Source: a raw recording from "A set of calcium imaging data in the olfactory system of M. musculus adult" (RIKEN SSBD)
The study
In vivo two-photon GCaMP imaging at several stages of the adult mouse olfactory system, comparing activity during nasal airflow (natural breathing, artificial sniffing or continuous flow) and during odors at several dilutions.

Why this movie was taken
It is one recording of many, here mitral/tufted cells of the olfactory bulb (dendrites in glomeruli, inferred) with valeraldehyde 1:10000 (read from the file label) and periodic airflow, one artificial sniff per 0.6 s (inferred). GCaMP variant not recorded. Both panels show the same 509 x 24 µm strip. Top: fluorescence in gray, fixed contrast. Bottom: dF/F against the mean of 41-46 s; black no change, red +30%, yellow +80%, white +150% or more, blue -25%, cyan -50%. The excerpt covers 41.0-60.8 s of a 315 s recording, 0.106 s per frame (mean of 3 scans), about 6 frames per sniff. Odor times are not recorded; the first of six presentations is inferred to start at about 48 s. There is no motion or bleaching correction, so tissue movement can also change brightness; detector offset was not subtracted. No structures are labelled, and the recording may be uneventful.

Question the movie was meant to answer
Does fluorescence along the strip change with the sniff cycle or around the inferred odor time, and if so where, when and in which direction?

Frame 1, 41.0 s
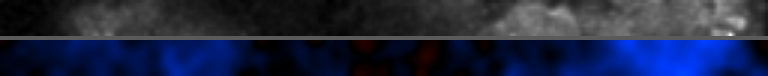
The strip probably crosses several glomeruli of the olfactory bulb, where sensory axons carrying one receptor type excite the apical dendrites of mitral and tufted cells. GCaMP in these output neurons brightens as calcium enters during depolarization and spiking, and dims as calcium is cleared. In other work, airflow alone can drive this circuit, partly because many sensory neurons respond to mechanical pressure, and periglomerular and short-axon cells inhibit the dendrites, so calcium can rise or fall with each sniff. The experiment asks whether valeraldehyde adds to, suppresses or retimes that airflow-driven activity.

No odor is expected yet. Resting fluorescence is patchy: a rounded, glomerulus-like compartment lies beside a broad bright zone with a few intense spots, a fainter patch occupies the opposite end, and dim tissue separates them, probably with little labelled dendrite. The broad zone next to the rounded compartment is about 25% below its own 41–46 s average, the faint patch is slightly below, and the dim tissue is near baseline. Calcium there is therefore probably low, perhaps between sniff-driven rises. A slower fluctuation or tissue movement could look the same, and one frame cannot separate these.

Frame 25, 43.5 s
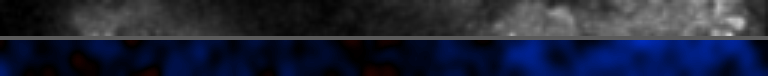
The output-neuron dendrites are cycling with the airflow before any odor is expected. In the broad bright zone, calcium peaks at about 20-30% above its mean at 41.3, 41.8, 42.5 and 43.1 s, falls to about 25% below between peaks, and is about 10% below and rising now. One rise and fall every 0.6 s is the sniff rhythm, so the zone was indeed caught between rises, and slow drift is ruled out as the cause.

The rounded compartment follows the same rhythm with less than half the swing, about 11% either side of its mean, and lags by about 0.06 s: it stays raised at 42.7 s, when its neighbor has already fallen, and is near its mean at 41.8 s, when its neighbor peaks. The delay is greater on the fall than on the rise, so its calcium also stays up longer. Glomeruli probably differ in sensory drive and local inhibition, which would offset their phases. The faint patch swings by about 10%, its inner lobe in step with the broad zone and its outer lobe slightly later. Outlines hold their place and neighbors diverge, so movement alone is unlikely, though small focus shifts may contribute.

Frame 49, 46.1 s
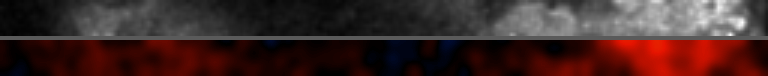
The output neurons are still cycling with airflow about two seconds before odor is expected, and each sniff looks much like the last. In the broad bright zone, calcium peaks at about 20-30% above its mean at 43.7, 44.3, 44.9, 45.4 and 46.1 s and falls to about 20-30% below between them. The 0.6 s spacing holds through every cycle, so each airflow pulse probably delivers one volley of axonal input, and a slower rhythm does not fit. Calcium rises nearly twice as fast as it falls, as expected if synchronized entry is followed by slower clearance.

The rounded compartment swings less and keeps its lag of about 0.06 s: it is near its mean at 44.8 s, when its neighbor is already about 20% up, and still raised at 44.5 s, when its neighbor has fallen to its mean. Weaker or slower sensory drive, or different local inhibition, could explain this. The faint patch follows with swings of about 10%, and its inner lobe rises and falls slightly ahead of its outer lobe.

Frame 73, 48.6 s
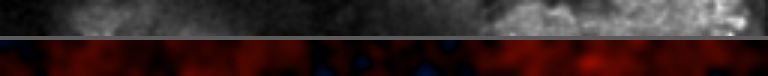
The output neurons are still following the airflow, and the inferred odor time of about 48 s passes with no clear odor response yet. Calcium in the broad bright zone peaks at about 20-30% above its mean at 46.6, 47.2, 47.9 and 48.5 s and falls to about 25% below at 46.4, 47.0, 47.7 and 48.2 s; it is slightly above its mean now, already past the latest peak. The first trough after 48 s is no deeper than the others, so it is an ordinary inter-sniff low rather than odor inhibition.

The rounded compartment keeps its short lag at troughs as well as peaks: it is slightly low at 47.8 s, when its neighbor is already rising. At that moment only the inner lobe of the faint patch is raised, because it leads the outer lobe by about 0.03 s in the airflow rhythm, perhaps as a separate glomerulus with its own timing. Both lobes peak at about 10-15% at 48.5 s, barely beyond their earlier sniffs. Either the odor has not arrived, or its effect is still within the sniff-driven swing.

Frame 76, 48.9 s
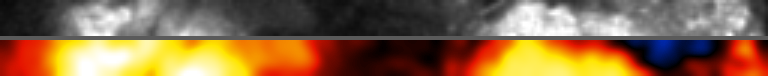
The output neurons now give what is probably their first odor response, far larger than their airflow swings. At 48.7 s calcium was near or below its mean along the strip. The outer faint patch then jumps to about 50-70% above its mean by 48.8 s and reaches 100–150% by 48.9 s, when its inner lobe and the rounded compartment also surge, the latter to about 80–100%. Such steep rises probably reflect a synchronized volley from valeraldehyde-sensitive axons driving dendritic depolarization and spiking. The outer lobe starts about 0.1 s before its usual airflow rise was due, so odor appears to advance the excitation as well as enlarge it. Outlines hold and neighbors diverge, so movement is unlikely.

The staggered onsets support separate glomeruli within the faint patch, perhaps differing in receptor sensitivity. The middle of the broad zone instead falls to about 20-25% below its mean at 48.8 s, where its sniff trough is due, so odor inhibition is not needed. The earlier single "broad zone" now looks mixed: its edge beside the rounded compartment surges too, and its intense-spot end rises by about 35-50%.

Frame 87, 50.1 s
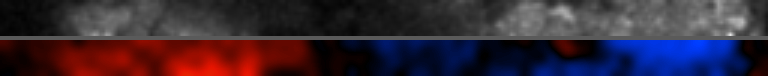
The odor response comes as sniff-locked bursts and is now fading. The faint patch and rounded compartment stay high at 49.2 s (about 100–150% and 70–100% above their means), sink by 49.4 s to roughly 60–110% and 30–40%, surge again at 49.7 s and sink by 49.9 s. Each inhalation probably delivers a fresh axonal volley, while incomplete calcium clearance holds the trough up. The outer lobe re-brightens by 49.5 s while the inner lobe is still fading, repeating its earlier lead. The outer lobe and rounded compartment again rise about 0.06-0.1 s earlier in the cycle than with airflow alone. In other work, stronger odor input shortens mitral/tufted latency, probably because axons reach threshold sooner (PMC6306510).

At 50.1 s, one sniff period after 49.5 s, the faint patch is only about 15–20% up and the rounded compartment near or below its mean. Odor withdrawal, adaptation or inhibition could explain this; a delayed third burst is not excluded.

The unexcited middle of the broad zone peaks at only about 13% above its mean at 49.0 s and 8% at 49.7 s, against 20–30% in earlier sniffs, while its troughs stay as deep. Odor inhibition, perhaps lateral, is therefore more plausible than I judged earlier, though focus shifts remain possible.

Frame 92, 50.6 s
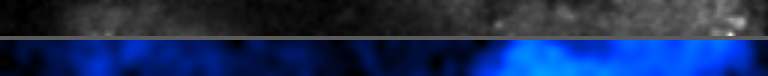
The odor-driven bursts have stopped, and the glomeruli now diverge. Airflow drive continues: calcium in the broad zone's middle climbs from about 20% below its mean at 50.1 s to about 17% above at 50.2-50.3 s, then falls to about 30% below by 50.6 s, one sniff cycle. That peak, larger than the two blunted ones though still below most pre-odor peaks, fits release from odor-evoked inhibition without proving it.

The rounded compartment misses this sniff, and the adjoining edge that surged with it shows only a brief plateau. Calcium in the compartment sinks steadily to about 30-35% below its mean, far deeper than its earlier airflow troughs of about 12%. Because their neighbor still responds, loss of airflow is unlikely; local inhibition, after-hyperpolarization or adapted axons could follow the strong excitation. The faint patch decays without another burst, reaching its mean at 50.4 s and about 10-15% below at 50.6 s, perhaps just its sniff trough. The delayed third burst I left open did not come, but odor offset and adaptation remain indistinguishable.

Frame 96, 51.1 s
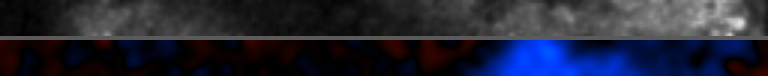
The output neurons outside the rounded compartment have returned to airflow-driven cycling, while that compartment stays suppressed through a second sniff. Calcium in the broad zone's middle climbs from about 30% below its mean at 50.6 s to about 22% above at 50.8 s, then falls slightly below by 51.1 s. This peak is back within its pre-odor range.

The faint patch rises to 10-15% above its mean and returns, so its earlier dip was probably a sniff trough. Its inner lobe leads again, as it did before odor, whereas its outer lobe led during odor; the two inputs may recruit these glomeruli in different order.

The rounded compartment does answer this sniff, but weakly and from a lowered level: it recovers from about 32% to 18% below its mean at 51.0 s, then starts to sink again. The adjoining edge comes within about 5%. Their sharp border with fully responsive dendrites favors a glomerulus-specific cause, such as lingering local inhibition, after-hyperpolarization or adapted axons, over lost airflow. In other work, suppressed mitral/tufted calcium was nearly always matched by reduced glutamate input (PMC8059884), which favors the axonal side.

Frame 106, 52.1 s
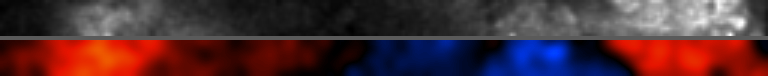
The output neurons keep following the airflow, but the faint patch's outer lobe now responds more strongly than before odor. Its calcium rises to about 40% above its mean at 51.6 s, falls slightly below by 51.8 s, then reaches about 50% above at 52.1 s. Lingering odor or raised sensitivity could explain this; focus shifts may add to it. The rapid fall weakens my view that slow clearance alone held up the odor-burst troughs: sustained input probably contributed. The inner lobe again leads, peaking at 51.4 s and fading as the outer lobe peaks, which supports their separate airflow timing.

The broad zone's middle falls to about 25-30% below its mean at 51.3 and 51.8 s, between peaks of about 15% above at 51.4 s and 35% at 52.1 s.

The rounded compartment stays suppressed but still swings weakly, from about 35% below its mean at 51.3 s to 20% below at 51.6 s, about 30% below by 51.9 s and 20% below now. Some drive therefore probably reaches it, riding on a lowered baseline that inhibition or reduced tonic input could produce.

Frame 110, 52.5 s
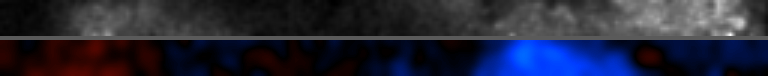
The output neurons complete another airflow cycle and begin the next, and the rounded compartment's suppression has not lifted. Calcium in the broad zone's middle falls from about 30% above its mean to about 28% below by 52.4 s, then returns near its mean by 52.5 s. This trough comes 0.6 s after the one at 51.8 s. The slower fall and abrupt rise fit calcium clearance followed by a synchronized inhalation-driven volley.

The rounded compartment and adjoining edge sink again, to about 25-30% below the mean, and the compartment itself regains only about 4% as its neighbor rebounds. The partial rise at 52.1 s was therefore a sniff peak on a lowered baseline, now about two seconds old, favoring lasting inhibition or reduced input over a brief after-hyperpolarization.

The faint patch's outer lobe dips to about 8% below its mean, then rises above it. The inner lobe falls first and, relative to the size of its coming swing, also rises first, so it still leads the outer lobe by a few hundredths of a second. Sniff-linked focus shifts could contribute to the shared trough.

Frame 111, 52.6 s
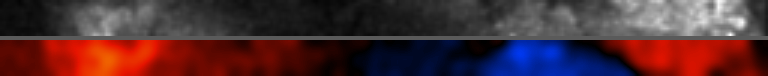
The next inhalation-driven volley has now reached most of the output-neuron dendrites, and the faint patch again responds more strongly than before odor. Calcium in its outer lobe jumps within one frame from about 6% above its mean to about 35%, and locally more than 40%, against pre-odor peaks of only 6-10%. This is the third enlarged rise in a row, after those at 51.6 and 52.1 s, so a chance fluctuation is unlikely; raised sensitivity or lingering odor could explain it. The inner lobe rises to about 15%, close to its pre-odor size, so the enhancement is mainly confined to the outer lobe.

The broad zone's middle completes its rebound to about 25% above its mean, taking about 0.2 s from trough to high. The rounded compartment recovers only from about 25% to 17% below, so weak drive still reaches it on a lowered baseline, consistent with lasting inhibition or reduced input. Tissue just inward of the faint patch, which also took part in the odor bursts, brightens by about 10%, so it probably holds sparse dendrites of a responsive glomerulus. A sniff-linked focus shift could add to this shared rise.

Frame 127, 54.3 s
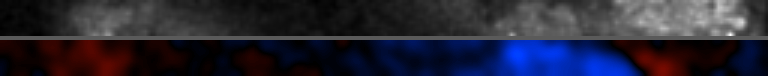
The output neurons keep cycling with the airflow, but the two regions that odor excited stay shifted in opposite directions about four seconds after the bursts ended. Calcium in the broad zone's middle peaks at about 20-25% above its mean at 53.3 and 53.8 s and falls to about 20-30% below at 53.1, 53.6 and 54.2 s, keeping the 0.6 s schedule and its pre-odor size; it is slightly raised now.

In the faint patch, the outer lobe's calcium still reaches about 35-40% above its mean at 52.8, 53.3 and 53.9 s, four to five times its pre-odor peaks. It drops to about 5% below between them, so its input is enlarged but still arrives sniff by sniff rather than being sustained. The inner lobe swings as it did before odor.

The rounded compartment swings too, on a lowered baseline: its peaks climb from about 14% to 11% below its mean by 53.9 s, while its troughs stay about 25% below. Its suppression has therefore not lifted; lasting inhibition or reduced input remains plausible. Slow focus drift could contribute, but would have to affect neighbors oppositely.

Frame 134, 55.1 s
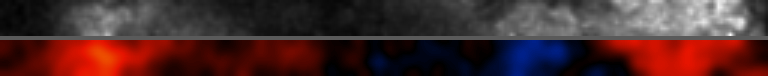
The output neurons pass through one full airflow cycle and into the next, and the rounded compartment continues to recover slowly. Its calcium peaks about 8% below its mean at 54.6 s, returns to about 24% below by 54.9 s, and is about 9% below now. Its peaks are clearly shallower than at 52-53 s, its troughs less so, and the adjoining edge rises slightly above its mean. Inhibition is probably waning or sensory drive returning, six seconds after odor excitation began. Its peak again lags the broad zone, which is highest at 54.4 s, supporting their separate timing.

The broad zone's middle falls to about 23% below its mean by 54.9 s, then rebounds to about 26% above. The faint patch's outer lobe drops from about 26% above to 7% below, then climbs to about 28% above and nearly 40% locally. That is still well beyond its pre-odor peaks but less than the 35-40% at 53 s, so its aftereffect has begun to decline. The inner lobe swings by only about 10%. The dim tissue beside the rounded compartment hardly changes, so these swings belong to the labelled glomeruli.

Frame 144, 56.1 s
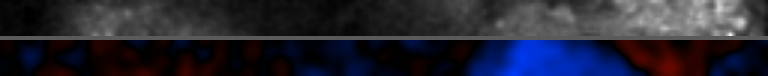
The output neurons go through nearly two more airflow cycles, and the odor aftereffects in the two regions excited by odor remain uneven. Calcium in the broad zone's middle falls from about 26% above its mean to about 26% below by 55.4 s, rises to about 18% above at 55.6 s, sinks to about 28% below at 56.0 s and is rising again, keeping the 0.6 s rhythm.

The rounded compartment peaks about 9% below its mean at 55.7-55.8 s, as its neighbor is falling, and it is low again now as its neighbor rises, consistent with delayed drive. It still falls to about 22-24% below in its troughs, little changed within this interval, so lasting inhibition or reduced input remains likely.

The faint patch's outer lobe reaches about 25% above its mean at 55.7 s, a little less than at 55.1 s but still about three times its pre-odor peaks. Its heightened response is therefore waning slowly rather than gone. The inner lobe again falls first, as expected from its earlier timing; its response is about as long as the outer lobe's, so it is shifted rather than briefer.

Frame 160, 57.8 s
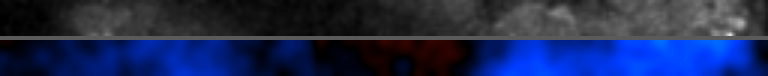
The output neurons complete nearly three more airflow cycles, and the rounded compartment's slow recovery continues about nine seconds after the odor bursts began. Its calcium peaks at about 8% below its mean at 56.4 s, 6% below at 56.9 s and 5% below at 57.5 s, while its lows stay at about 20-23% below. Suppression is therefore probably lifting as inhibition wanes or axonal drive returns, but the compartment has not regained its pre-odor peaks of about 10% above. It peaks at 56.4 s as the broad zone's middle is already fading, again consistent with delayed drive.

Calcium in the broad zone's middle falls to about 25-30% below its mean at 56.7, 57.2 and 57.8 s, and reaches about 17-27% above between these lows.

The faint patch's outer lobe peaks at about 20-23% above its mean and falls to about 10% below, supporting a fading aftereffect that still exceeds its pre-odor swings. At 56.5 s its inner lobe is already low while the outer lobe remains raised, consistent with the inner lobe's earlier timing.

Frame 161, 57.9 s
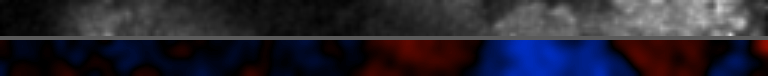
The next inhalation-driven volley is reaching the output neurons, and the rounded compartment again lags behind. Calcium in the broad zone's middle jumps within one frame from about 26% below its mean to about 6% above. Such a steep rise fits synchronized axonal input opening dendritic calcium channels, and it comes nine 0.6 s sniffs after the similar rebound at 52.5 s. The intense-spot end climbs too, but part of it stays slightly below its mean.

The rounded compartment recovers only from about 22% to 16% below, consistent with delayed drive on a still lowered baseline. The faint patch rises from 10-15% below to near its mean, so this frame does not show whether its enhanced response persists.

Dim tissue on the rounded compartment's other side is only slightly raised in both frames. It shows no steady sniff rhythm before odor, so this is probably noise or slow background and says little about either dendritic timing or focus.

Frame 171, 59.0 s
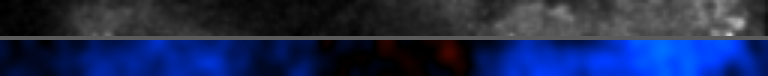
The output neurons complete nearly two more airflow cycles, and the rounded compartment's sniff peaks return to about its pre-odor mean, though not to their pre-odor height, ten seconds after the odor bursts began. Its calcium climbs from about 16% below its mean to within about 5% at 58.2 s and again at 58.7-58.8 s, its best recovery since odor, but before odor it peaked about 10% above. It still falls to about 20% below by 58.5 and 59.0 s, deeper than its pre-odor lows of about 12%. Phasic axonal drive has probably partly returned, while residual inhibition or reduced tonic input keeps the whole cycle low.

The broad zone's middle swings from about 25% below its mean at 58.4 s to 23% above at 58.7 s, then to about 29% below now: a fast volley followed by slower clearance. The faint patch's outer lobe peaks at about 10-16% above, close to but still slightly beyond its pre-odor size, and its inner lobe again falls first.

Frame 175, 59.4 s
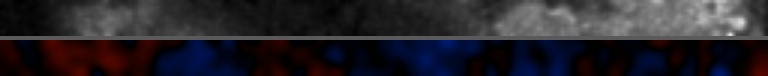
The output neurons go through most of one airflow cycle, and the rounded compartment's partial recovery holds. In the broad zone's middle, calcium climbs from about 29% below its mean to about 24% above by 59.2 s, nearly holds at 59.3 s, then drops to its mean by 59.4 s. Its steepest single-frame rise is still larger than this fall, so a brief volley followed by slower clearance remains the simplest reading, though local inhibition may help end the drive.

The rounded compartment is still about 19% below its mean at 59.1 s, when its neighbor has already begun to rebound. It comes within about 2-3% by 59.3 s and holds there as the neighbor fades, again fitting delayed, longer-lasting calcium on a lowered baseline; its pre-odor peaks were about 10% above.

The faint patch's outer lobe peaks near 14% above its mean, still somewhat beyond its pre-odor peaks of 6-10%, so the odor aftereffect is mostly but not fully faded. The inner lobe falls first, to about 4% below, in keeping with its earlier phase.

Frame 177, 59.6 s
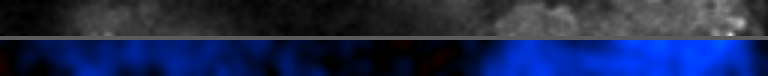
The output neurons run down into their next inter-sniff low, and the glomeruli reach it in staggered order. In the broad zone's middle, calcium drops from its mean to about 19% below by 59.5 s, then eases only to about 24% below. This low comes 0.6 s after the one at 59.0 s. A steep fall that then levels off fits axonal drive ending and dendritic calcium being pumped out toward a floor, possibly sped by local inhibition.

The rounded compartment is only about 11% below its mean at 59.5 s and falls further afterward, to about 19% below, so its lag of some 0.06 s persists and is greatest on the fall. That low is close to its last two and shallower than the 30-35% after odor, but still deeper than the 12% of its pre-odor troughs, so recovery is partial.

The faint patch's outer lobe drops from about 5% above to about 10% below over two frames, after its inner lobe had already dipped. A sniff-linked focus shift could add to the shared fall, but the staggered timing argues against it as the sole cause.

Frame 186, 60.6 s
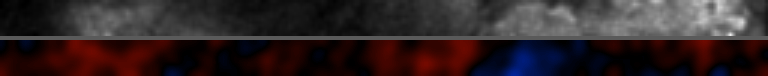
The output neurons complete one airflow cycle and pass the peak of the next, and the rounded compartment remains partly suppressed about 12 s after the bursts began. In the broad zone's middle, calcium rises from about 24% below its mean to about 28% above at 59.8 s, falls to about 24% below by 60.2 s, rebounds to about 18% above at 60.4-60.5 s and is already near its mean. This fits sniff-driven volleys; the smaller second peak may only reflect sampling.

The rounded compartment reaches about 5% below its mean at 59.8-60.0 s, holding as its neighbor fades, but returns to about 22% below by 60.3 s. Averaged over the sniff it is still about 10% lower than before odor, in both its lobes, so inhibition or reduced input probably lingers.

The faint patch's outer lobe peaks at about 11-13% above its mean, close to but slightly above its pre-odor 6-10%. Dim tissue beside the rounded compartment drifts by less than 10% without following the sniffs, so it probably holds few active dendrites.

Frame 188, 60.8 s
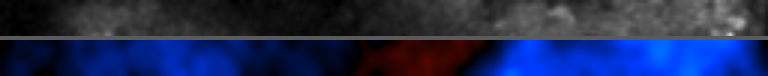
The output neurons run down into another inter-sniff low, with the odor's aftereffects reduced but not gone. In the broad zone's middle, calcium falls from near its mean to about 16% below by 60.7 s and 28% below now, two sniff periods after the low at 59.6 s and as deep as before odor. Axonal drive has probably ended and calcium is being cleared, perhaps sped by local inhibition. The rounded compartment sinks from about 7% to 22% below its mean, and its smaller lobe falls with it. Before odor its lows were only about 12% below, so its whole cycle still sits lower.

The faint patch drops to about 10-15% below its mean, close to its recent troughs. Its inner lobe again falls first while the outer lobe is still near its mean, which reflects an earlier rather than a briefer response.

Dim tissue beside the rounded compartment stays about 5-10% above its mean. It has no consistent relation to the sniff here, so it gives no good evidence of a separate phase and little about focus.

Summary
Olfactory sensory axons excite mitral and tufted cell dendrites within glomeruli, and local interneurons shape the response. GCaMP reports the resulting calcium. From 41 to 48.7 s, before any clear odor response, calcium in the broad zone's middle swung about 25% either side of its mean, consistent with one volley and clearance per 0.6 s airflow cycle. The rounded compartment swung about 11% and lagged by about 0.06 s.

At 48.8-48.9 s, probably as valeraldehyde arrived, the faint patch rose to 100-150% above its mean and the rounded compartment to about 90-110% by 49.0 s, with a second burst at 49.6-49.7 s. The faint patch's outer lobe and the rounded compartment rose about 0.06-0.1 s earlier in the cycle than with airflow alone. The broad zone's middle was not excited, and its peaks were blunted to about 10%. By 50.1 s the bursts were fading.

Airflow cycling then continued, unchanged in size in the broad zone's middle. The rounded compartment sank to 30-35% below its mean and recovered slowly; at 60 s it was still about 10% lower than before odor. The faint patch's outer lobe gave enlarged sniff responses from 51.6 s, greatest near 53 s (about 40%), declining to about 10-15% by 59-60 s, against 6-10% before odor.

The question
The movie answers partly. Fluorescence changes with a 0.6 s rhythm matching the sniff cycle, rising and falling most clearly in the broad zone: it is low at 41.0 and 60.8 s and high at 52.6 s. Around the inferred odor time, the faint patch and rounded compartment brighten strongly at 48.8-49.2 and 49.7 s. The first is still raised at 50.1 s. Afterward they diverge, as 52.6 s shows: faint patch up, rounded compartment down, while the broad zone keeps cycling. Odor therefore appears to add to, retime and then, in one compartment, suppress the airflow-driven activity.

In-plane movement stays well under 1 µm, and local, opposite changes argue against movement alone; small focus shifts cannot be excluded. However, odor and sniff times are unrecorded, and this is one presentation without an air-only control, so valeraldehyde as the cause remains an inference.

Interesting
1. Excitation in the rounded compartment gives way to suppression that outlasts the excerpt, more than ten seconds later, while its neighbor keeps cycling. This could be glomerulus-specific inhibition, adapted axons or reduced tonic input. In other work, suppressed mitral/tufted calcium was nearly always matched by reduced glutamate input (PMC8059884), which favors the axonal side. I am confident of the change, not its cause. Imaging axons and dendrites together, with and without local GABA receptor block, would help separate these.

2. The outer lobe's sniff responses grow after the bursts, over several sniffs, and then decline. They return to the later airflow phase rather than the early odor phase, which fits raised sensitivity somewhat better than lingering odor, but neither is shown. Repeated trials with measured odor concentration and air-only controls would test it.

3. Compartments keep different sniff timing: in every airflow period the rounded one lags the broad zone by about 0.06 s and the inner lobe leads the outer by about 0.03-0.05 s, yet during odor the outer lobe leads. Stronger odor shortens mitral/tufted latency elsewhere (PMC6306510), so the outer lobe may be the more sensitive. The steady airflow lags are secure; the odor advance rests on two bursts sampled at 0.1 s. Faster imaging with recorded airflow and several concentrations would test it.

